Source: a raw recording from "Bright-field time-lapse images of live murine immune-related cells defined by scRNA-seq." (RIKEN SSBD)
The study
The depositors filmed single live mouse cells in bright field, then isolated each with an automated cell picker and profiled it by single-cell RNA sequencing, which gave its type. One set covers three cell lines (T cell, leukemia, hematopoietic progenitor); the other, which includes this movie, covers primary peripheral blood mononuclear cells (CD4+ T, CD8+ T and B cells).

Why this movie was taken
It is one recording of many in a collection pairing label-free movies with sequencing-defined cell types, and was not chosen for any event. It shows one primary cell typed as CD8+ T. Greyscale transmitted light, Nikon Ti2-E inverted microscope, 20x objective, one focal plane; there is no fluorescent reporter, and brightness depends on optical contrast and focus. 30 frames, 1 min apart, 0 to 29 min. The field is 32 x 32 µm, enlarged 4x from 100 x 100 pixels (0.08 µm per pixel as shown), so fine detail is limited. The crop appears to be re-centred on the cell in each frame (inferred), so travel across the dish cannot be read. No treatment or stimulus is recorded; medium, temperature and substrate are unknown.

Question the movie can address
What do the cell's outline, size and internal bright-field texture look like over 29 min, and do they change?

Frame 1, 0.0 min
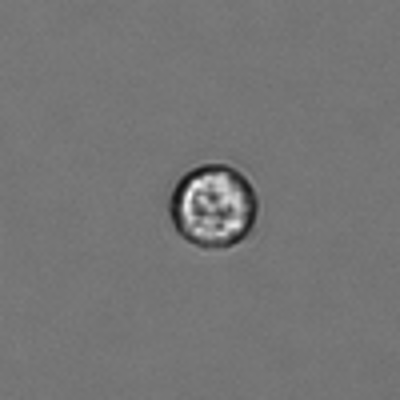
A circulating CD8+ T cell patrols as a small, quiet lymphocyte until its T cell receptor meets a matching peptide on MHC class I. From other work, a resting cell of this type carries a large nucleus of largely condensed chromatin, a thin rim of cytoplasm with few mitochondria, and a cortex of actin tied to the membrane by ERM proteins, which keeps it round and covered in short microvilli. Chemokine or integrin signals break that symmetry into a leading edge and a uropod within minutes, while antigen drives spreading and, over many hours, growth. Here no stimulus is recorded, so the movie probes what the cell does on its own: whether it holds its shape, polarises, blebs, swells or shrinks.

At the start the cell is unpolarised, with a nearly circular outline about 7 µm across, a size that fits a small resting lymphocyte better than an enlarged blast. It extends no visible lamellipod, uropod or bleb, and its smooth, unbroken edge suggests an intact membrane under even cortical tension. The mottled interior probably combines chromatin clumps with overlying organelles, though focus also shapes this pattern, so single patches cannot be assigned. Roundness alone cannot separate quiescence from weak adhesion or cool medium.

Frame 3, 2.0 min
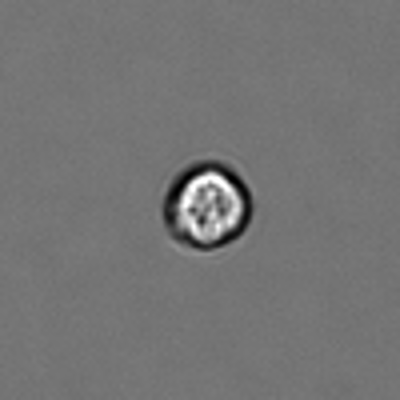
The T cell begins to lose its radial symmetry while it is already travelling: it shifts about 10 µm in each of the first two minutes, more than its own diameter, in one direction past the faint, fixed background texture. It is still nearly round, so this travel need not be crawling. Slow fluid flow could carry a weakly attached cell, and swimming is possible; in other work, human naive T cells crawled at about 14 µm/min and swam at about 6 µm/min (PMC10562802).

Its outline is slightly angular at 1 min. By 2 min one flank, slightly toward the leading side, carries a low, broad shoulder set off by a shallow notch, and the bright interior sits off-centre, away from it. The shoulder could be cytoplasm pushed into a locally softened cortex (the start of a bleb or ruffle), an early actin-driven protrusion, or cytoplasm beside an off-centre nucleus.

The cell stays about 7-8 µm across, so it is not visibly spreading. The mottling rearranges each minute, which fits rolling or moving organelles, but the darker rim at 2 min suggests a change in focus or cell height, so this is not evidence of chromatin remodelling.

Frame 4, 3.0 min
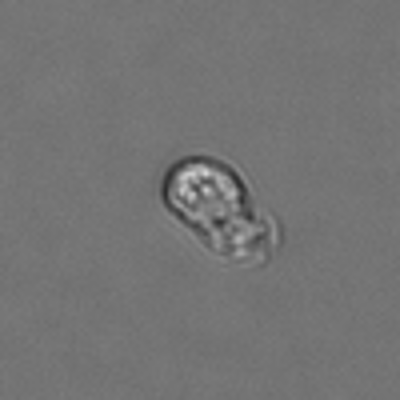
The T cell breaks symmetry within a minute, stretching from a sphere about 7 µm across into an elongated form about 11-12 µm long while it travels about 13 µm. A compact, rounded body, probably holding the nucleus, tapers into a broad, thin extension with an irregular interior and faint curved margins. The extension points toward the leading side, about 35 degrees off the path, so a ruffling leading edge is the best reading and a trailing uropod is unlikely in this frame. In other T cells, Rac and Arp2/3-driven actin builds such a front while myosin II contracts the rear. Fresh blebs could give the same margins. If fluid is carrying the cell, its leading side need not be a true front.

The extension lies on a different side from the earlier shoulder, so that shoulder probably did not become it, unless the cell rolled. The body's weaker contrast fits flattening, though focus may contribute. This speed suits cytoskeletal remodelling rather than growth, and makes the early roundness look like a transient state. The cell was already travelling before it elongated, so the extension did not start the movement.

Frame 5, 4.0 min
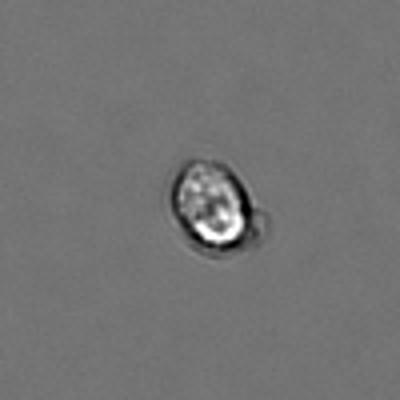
The T cell pulls back into a compact body within a minute while travelling about 13 µm further toward the side where its extension lay. It shortens from about 11-12 µm to an oval about 8 by 6 µm, and the broad extension is gone except for a small, faint, rounded projection on a flank toward the leading side. If the cell is crawling, the natural reading is that the rear contracted and the body flowed forward into the extension, completing a stride rather than cancelling it. If fluid is carrying it, actin in the extension may instead have disassembled while myosin II tightened the cortex and drew the cytoplasm back.

The darker rim and bright crescent near the former extension's end fit a thicker, rounder cell, with focus also contributing, so the smaller footprint need not mean lost volume. The remaining projection, toward the leading side, could be a remnant of the extension or a new bleb, and is less likely to be a uropod. The quick shape change favours reversible cytoskeletal activity over injury. The cell moves by more than its own length between frames, so several smaller changes could go unseen.

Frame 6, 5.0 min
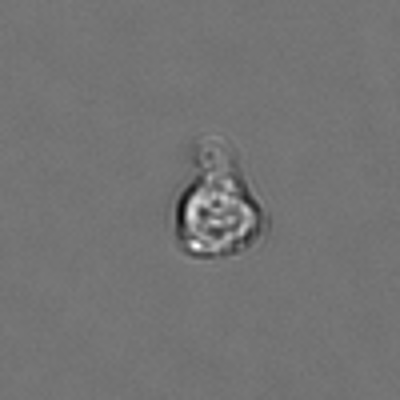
The T cell changes shape again a minute after rounding up, now with its projection at the trailing end of its path, so its activity uses both ends of one axis. It becomes pear-shaped, about 10 µm long: a body still 6-7 µm wide tapers into a narrow, faint, round-tipped projection about 3 µm long, at an end that was smooth at 4 min. The flank projection toward the leading side is no longer visible.

The narrow neck, knobbed tip and trailing position resemble a uropod, which in other T cells is held by myosin II and ERM proteins and collects organelles; the dark dot inside could be such an organelle. The cell covers about 7 µm in this minute, slower than before, which would suit a crawling cell with a lagging tail. A bleb remains possible, and a cell rolling along its path would also carry a leading projection round to the rear.

The body's rim and bright crescent weaken, fitting some flattening, with focus contributing. A ring-like boundary inside may be the nuclear margin, suggesting that the nucleus stays in the body while cytoplasm fills the projection.

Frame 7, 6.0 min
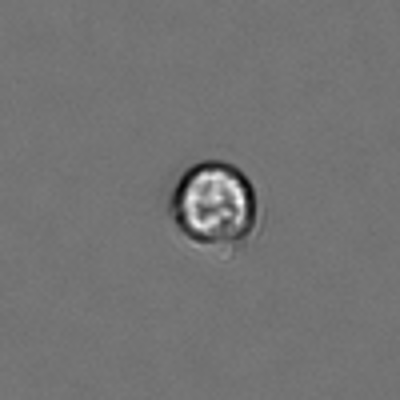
The T cell draws its trailing projection back into a nearly circular body, about 7 µm across, down from about 10 µm long a minute ago, while it keeps travelling at about 7 µm/min. If the projection was a uropod, it has been retracted as myosin II contracted the rear and any adhesion there let go. This second rounding supports repeated changes of shape without a halt in travel, though one frame per minute could miss reversals and cannot set their period. The heavy rim and bright interior fit a taller, rounder cell, with focus contributing, so the smaller footprint does not show volume loss.

A faint bump, about 1 µm long, now protrudes at the leading end, opposite the former projection. It could be a bleb or a small new pseudopod. If the cell rolled along its path, it could instead be the remnant of the old projection carried from rear to front. Such rapid loss means that no stable uropod is established. The ring suggested as a nuclear margin at 5 min cannot be followed here, leaving that identification uncertain.

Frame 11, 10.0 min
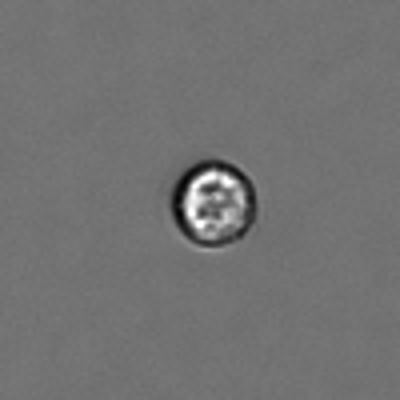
The T cell stays nearly round, about 7 µm across, at each time point from 6 to 10 min, yet it still travels about 41 µm in these four minutes. Roundness therefore is not rest, and this spell travels as fast as the elongated ones. Either the cell crawls or swims with protrusions too small or brief to register, or slow fluid flow carries it with little adhesion while even cortical tension keeps it round. The second reading is at least as likely here, because no sustained front accompanies the movement. A cell of this size rolling without slipping would turn almost half a revolution each minute.

The edge is not wholly quiet. The bump at 6 min is gone by 7 min, a small projection of about 1 µm appears on another flank at 8 min, and a fainter one sits elsewhere at 9 min before the outline is smooth at 10 min. These fit small blebs or abortive actin protrusions, but a rolling cell could carry one persistent knob in and out of view. The shifting mottling is compatible with rolling or organelle movement. The intact, stable outline shows no progressive blebbing, swelling or lysis.

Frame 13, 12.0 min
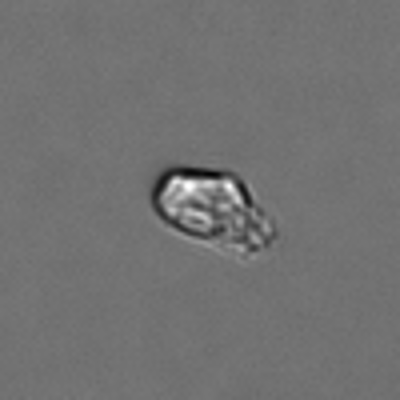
The T cell leaves its compact spell and elongates along its path again, at a travel speed little different from that of the round phase. At 11 min a faint, irregular knob about 2 µm wide breaks the smooth edge on one flank while the body stays round and the cell advances about 12 µm. By 12 min, about 9 µm further on, the whole cell is about 11 µm long, its body narrowed to 5-6 µm and running into a broad, low-contrast, scalloped end on the leading side. This recurrence of the 3 min form, with the thin end again leading, shows that the round phase was reversible and left the remodelling machinery intact.

If the cell is crawling, Arp2/3-driven ruffling at the leading end and myosin II tension in the smooth-edged body would explain this form. A cluster of blebs could look similar; a folded uropod fits poorly with the leading position. The two protrusions point in different directions, so the cell either turned or replaced the first. The body's straight, angular flanks suggest uneven tension or adhesion pulling on the cortex, and its rearranged interior fits deformation or rolling.

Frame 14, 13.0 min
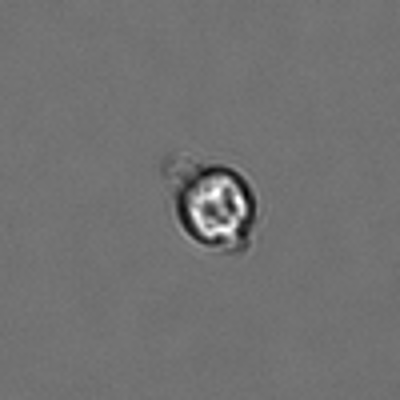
The T cell rounds up for a third time but keeps small projections at both ends of its path, while it travels about 9 µm without reversing. In one minute the body goes from about 11 µm long to a near-circle 6-7 µm across. Rear contraction with the body flowing forward, or actin disassembly in the scalloped end, could have shortened it. The heavier rim and bright interior fit a thicker cell, with focus contributing.

At the leading side, where the broad end lay, a knob of about 1 µm remains at a gap in the dark rim, probably a remnant continuous with the body rather than a membrane tear. At the trailing side, the cell bears a faint, rounded veil about 2-3 µm wide. The veil trails, so a new lamellipod is unlikely if the cell is crawling; trailing membrane, a small tail or a pale bleb fits better. Rolling could instead have carried part of the old leading end round to the rear. The direction of travel has not flipped, so two active ends do not show that polarity has reversed.

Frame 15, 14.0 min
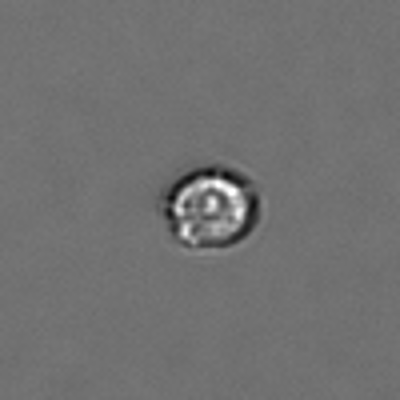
The T cell resorbs both end projections and becomes a single compact oval, yet it covers another 9 µm along the same path. The trailing veil and the leading knob are both gone within a minute, so neither was a lasting front or tail; the veil was more likely trailing membrane, a short-lived bleb or a remnant. Rolling could also have turned either one above or below the body. Loss of visible projections without loss of travel again means that shape alone does not tell whether the cell is crawling or being carried.

The body broadens to roughly 7.5 by 6.5 µm. Returned cytoplasm and slight flattening could explain this, with focus contributing, so it is not evidence of swelling.

The cortex is perhaps not yet uniform: the dark rim thins along one flank beside a bright internal patch, possibly a fold or a locally softened site. Uneven focus can also weaken one side of the rim, as it does when the cell is smoothly round. Narrow breaks elsewhere may be small surface folds, and the outline remains continuous, with no sign of rupture. A ring about 2-3 µm wide appears inside, too small to be called the nucleus with confidence.

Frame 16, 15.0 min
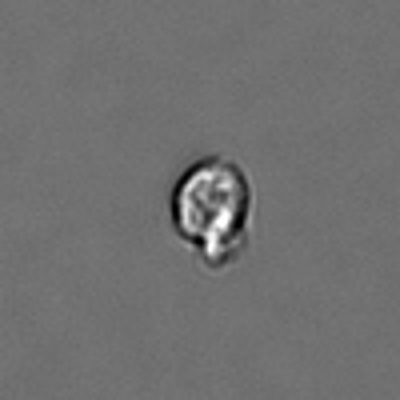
The T cell pushes out a new projection at its leading end after only about a minute of compactness, so the resorption at 14 min was a pause in its surface activity rather than a return to rest. The body narrows to about 6 by 7 µm and carries a rounded knob about 2 µm long, with a faint curved fold on one side, giving a total length near 9 µm. The cell travels about 11 µm in this minute, straight toward the side that bears the knob.

A bright streak runs from the interior through a gap in the dark rim into the knob, which suggests cytoplasm continuous through a neck, although refraction at the neck could brighten it. Myosin-driven pressure pushing cytoplasm through a weakened patch of cortex would produce a leading bleb like this, and the side fold could be a ruffle. A uropod would be expected at the opposite end, unless the cell is being rolled along.

The knob lies near the thin-rimmed flank seen at 14 min but not clearly on it, so it only weakly supports local softening there. The small internal ring is no longer recognisable, leaving its identity open.

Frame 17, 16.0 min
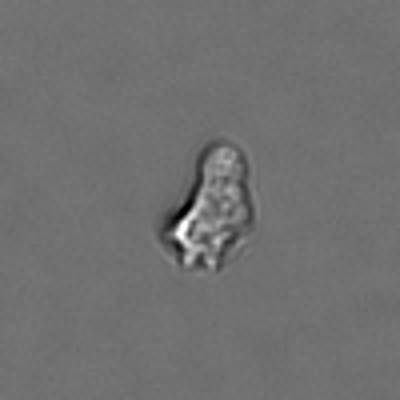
The T cell abandons its compact body for one of its most extensively remodelled shapes, which implies the whole cortex was reorganised rather than one local bleb growing. Within a minute, while it travels about 11 µm, the 6 by 7 µm body becomes a tapered form about 10-11 µm long. A smooth, rounded lobe about 4 µm wide now trails, while the broad leading end is angular and carries two prongs 1-1.5 µm long, on the same side as the 15 min knob.

This arrangement best fits ruffles or small pseudopods at the front and a smooth, rounded rear, if the cell is crawling. The lobe is then less likely to be a forward pseudopod, and the 15 min knob less likely to have been a uropod. If the cell is instead rolled along by fluid, front and rear carry no such meaning.

The interior contrast falls as the footprint grows, fitting flattening, with focus contributing. The sharp flank corner, where contrast stays high, suggests a thick fold or cortex pulled taut at an adhesion. The nucleus cannot be placed; the faint waist might mark its squeezing.

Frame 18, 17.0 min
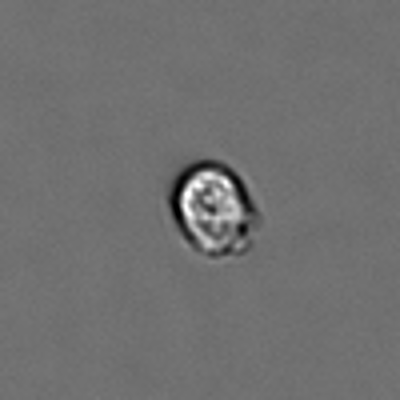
The T cell recovers from a strong deformation within a minute, so the 16 min shape was another reversible excursion rather than the onset of a lasting form or damage, and it travels about 13 µm meanwhile. The 10-11 µm tapered form becomes a smooth oval about 8 by 6 µm; the narrow trailing lobe and sharp flank corner are gone. Myosin II contraction probably drew the rear lobe in and restored rounded tension while any adhesion at the corner let go. The heavy rim and bright interior fit a thicker cell, with focus contributing.

The cell keeps two small projections toward its leading side, a rounded knob about 1.5 µm wide and a fainter tip, with a dark cleft between them. Their spacing, about 2-2.5 µm, and their leading position resemble those of the 16 min prongs, so they may be the same structures after a slight turn. That would favour a leading edge that survived the rounding, with the rear drawn in behind it, but new blebs or folds could look the same. The rearranged interior still does not reveal the nucleus.

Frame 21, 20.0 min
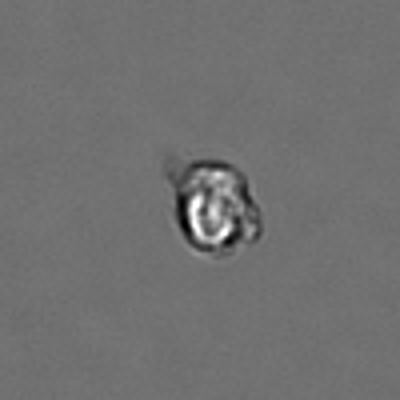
The T cell keeps its surface activity on its leading side for several minutes, so it may be holding a weak polarity even while the body rounds and travels about 22 µm between 17 and 20 min. The two small projections at 17 min give way by 18 min to a rounded knob reaching about 2-3 µm out through a narrow neck. By 19 min the knob has shrunk to about 1.5-2 µm on a nearly round body, and at 20 min a folded flap about 3 µm long lies along much the same flank. Repeated blebbing or ruffling at a persistently active front would do this, as would one knob on a slowly turning cell. A uropod-like rear is a poor fit because this side leads.

At 20 min the cell also shows a faint, thin process about 2-3 µm long on the trailing side, perhaps a retraction fibre or small tail lying out of focus. The body becomes uneven, with a lower-contrast cap beside a brighter oval interior. The cap lies toward the rear, so it does not look like cytoplasm spreading ahead of the nucleus, and the nucleus itself is not established.

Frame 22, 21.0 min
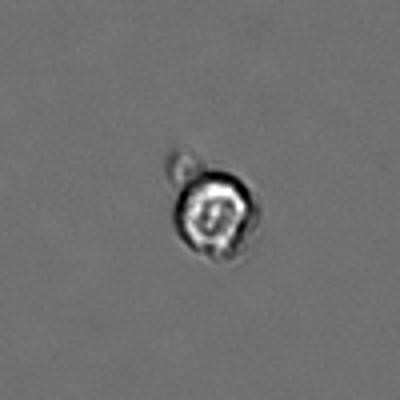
The T cell tightens into a round body and now bears its main projection at the trailing end, still on the axis of its path, as it travels about 13 µm. The folded flap shrinks within a minute to a faint sliver on its old flank, while a pale, rounded projection about 2.5 µm across stands where the thin process was. Its trailing position in two successive frames suits a small tail or uropod better than a new ruffling front, if the cell is crawling. Myosin-driven pressure could also be inflating a bleb in weakened cortex at the rear, and a cell rolling along its path could have carried a leading projection round. Activity at the leading side has faded, so the one-sided polarity is weak.

The body, now about 6.5 by 7 µm, regains a heavy rim and bright interior, fitting a taller, rounder cell, with focus contributing. Its rim breaks into small bumps at the leading end, so cortical tension is probably still uneven. A ring about 3 µm wide inside seems small for this cell's nucleus and may be partly refraction.

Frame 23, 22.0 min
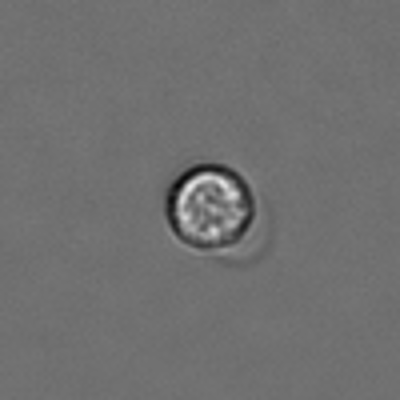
The T cell appears to replace its small projections with one smooth, broad and nearly empty bulge on its leading side, as it travels about 10 µm. The pale trailing projection of 21 min is gone, and the body is almost circular, about 7 µm across. The very faint, rounded bulge reaches roughly 2 µm beyond it, near the earlier bumpy rim and sliver.

Its smooth arc and lack of internal texture fit a clear bleb: membrane lifted off a weakened cortex and filled with dilute, organelle-poor fluid. In other work, CD8+ T cells with reduced Arp3 make transient, balloon-like protrusions of this kind at the leading edge (PMC7028084). A thin, out-of-focus lamellipod is an equally good fit to its position. A bulge that persists or grows would suggest loss of cortical attachment or early injury, so one frame cannot decide.

The body's rim continues beneath the bulge, so the main cell boundary is still held. Its slight widening and softer interior contrast may reflect focus rather than swelling, and the 3 µm ring is no longer distinct, making it a poor candidate for the nucleus.

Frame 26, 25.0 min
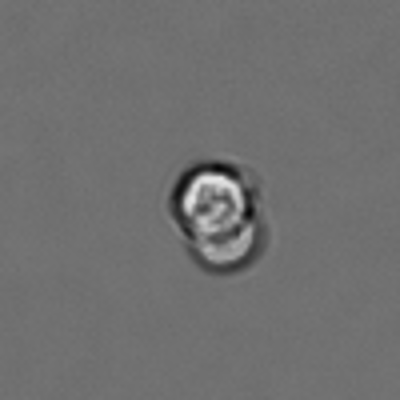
The T cell keeps protruding from its leading side for four minutes while the form of that protrusion changes and the cell travels about 28 µm, so its activity looks locally sustained rather than freshly triggered each time. The empty bulge of 22 min becomes a broad, uneven veil by 23 min, then a narrow fold along the same side at 24 min. This makes a thin lamellipod or ruffle more likely than a clear bleb, and is the movie's best evidence so far for an active front.

Beside it, the cell pushes out a necked knob about 2.5 µm long at 23 min, which becomes a textured, lower-contrast tip at 24 min and nearly disappears by 25 min.

By 25 min a smooth lobe about 3 µm deep stretches the cell to about 9-10 µm along its path. Its bright, texture-poor interior suggests that cytoplasm, largely without big organelles, has filled it, probably driven by myosin pressure. The dark band at its base could be residual cortex, as beneath a bleb, or a fold or nuclear edge. Rolling could have aligned separate protrusions, but keeping them on the leading side for four minutes makes this less likely. The body keeps a strong rim, without visible lysis.

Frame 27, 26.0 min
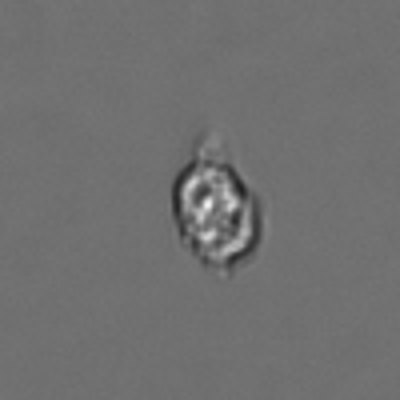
The T cell appears to fill its smooth leading lobe with mottled contents rather than pull it back, and travels about 8 µm as it does so. The main outline remains about 8-9 µm long, but the dark band at the lobe's base has broken up and mottling now reaches much of the former lobe, leaving a clear crescent along one flank. Myosin-driven pressure may have pushed organelles, and perhaps the nucleus, forward as the cortex at the lobe's base was partly dismantled. Rolling or a focus change could also hide the band, so full merging is not shown.

At the trailing end, the cell now carries a faint, tapering process about 2.5-3 µm long, bringing its total length to about 12 µm. With the lobe leading and the process trailing, a uropod or an adhesion-held tail is the best reading for a crawling cell; a new veil or ruffle would be out of place there.

Small teeth and a tip of about 1 µm roughen the leading end, so its cortex is no longer smoothly inflated. They could be ruffles, small blebs or retraction folds. The rim around the body shows no obvious rupture.

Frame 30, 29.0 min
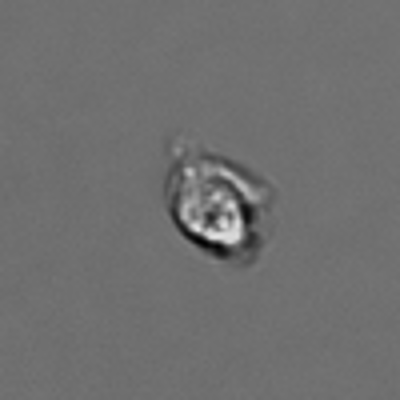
The T cell takes on two lobes, merges them and then folds its surface, so it is still remodelling and travelling about 10 µm/min when the recording ends. At 27 min both small end projections are gone and a waist divides the roughly 10-11 µm cell into two similarly wide, mottled lobes, one behind the other along its path. The waist lies near the old lobe's base, so the body may be flowing forward through it. In T cells crossing endothelium, myosin IIA helps squeeze the nucleus through narrow gaps (PMC3777879), but no barrier or nucleus is visible here. Rejoining by 28 min argues against division.

At 28 min the smooth, broad end trails and the ragged, narrower end leads, with interior streaks that are probably folds or stretched organelles. By 29 min the cell carries a long fold along one flank of a compact body, a faint tip at the rear and veils, probably ruffles, though blebs could contribute.

From 23 min the footprint stays larger, about 58-66 µm² against 42-50 µm² in earlier compact frames, while the main body stays about 7 µm across. This fits flattening and thin protrusions, with focus contributing, rather than proven growth. Over 29 min the cell travels about 285 µm in a nearly straight line, without division or visible lysis. Its shape changes show mechanical activity, but crawling and carriage by fluid cannot be fully separated, and activation state stays unknown.

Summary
A CD8+ T cell sets its shape by balancing actin-driven protrusion, myosin II contraction of its cortex and adhesion; these roles come from other work, as no molecule is labelled here. The cell starts as a smooth sphere about 7 µm across (0 min), then stretches to 11-12 µm at 3 min and rounds up by 4 min. It has a narrow trailing projection at 5 min, stays compact with brief bumps from 6 to 10 min, and elongates again at 12 and 16 min, each time recovering within a minute. From 17 min it is rarely smooth: knobs, flaps and veils come and go, a leading lobe fills at 25-26 min, a waist appears at 27 min and is gone by 28 min, and a long fold lies on one flank at 29 min. Throughout, the cell moves past the faint fixed background at about 10 µm/min in a nearly straight line, about 285 µm in all, and no slower on average when round. Its elongations and projections lie mostly along that path, at either end. Probably the cortex repeatedly loosens locally and then retightens. The axis lasts, but no single front or tail shape does. Division or lysis is not visible.

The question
The movie answers this partly. Outline clearly changes: the cell is round at 0 and 6 min, oval at 14 min, round with a trailing projection at 21 min and folded at 29 min, with strong elongation at 3, 12, 16 and 26-29 min. Size is less certain. The main body stays about 6.5-7.5 µm across, but the whole footprint grows from about 42-50 µm² in compact frames before 23 min to about 58-66 µm² from 23 min onward. Flattening, thin protrusions and focus could explain this, and projected area is not volume, so net growth is not shown. Internal texture rearranges nearly every minute, yet rolling, cell height and focus could all cause this, and the nucleus is never securely identified. The cause of the changes and the activation state remain unanswered.

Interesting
First, the cell travels steadily whether round or elongated. I am confident of the travel, which assumes a still stage, but not of its cause. Its speed lies between the swimming (about 6 µm/min) and crawling (about 14 µm/min) speeds reported for human naive T cells (PMC10562802). However, another CD8+ T cell in this collection stays round and moves about 8 µm/min just as straight, so slow fluid flow may carry this one too. Imaging adhesion on ICAM-1 and a non-adhesive surface, with drifting beads as flow markers, would separate crawling, swimming and drift.

Second, the leading side keeps protruding from 22 to 25 min while the form changes from smooth bulge to veil, knob and lobe. One active cortical site might support both blebs and ruffles. My confidence is low to moderate, because a cell rolling along its path could also align protrusions with it. Three-dimensional imaging of F-actin and membrane, with Arp2/3 or myosin II inhibition, would test this.

Third, the waist at 27 min lies across the path of travel and could mark the body or nucleus being squeezed forward by myosin II. My confidence is low, as a fold could look similar and no barrier is visible. A DNA dye with labelled myosin II would show whether both narrow together.

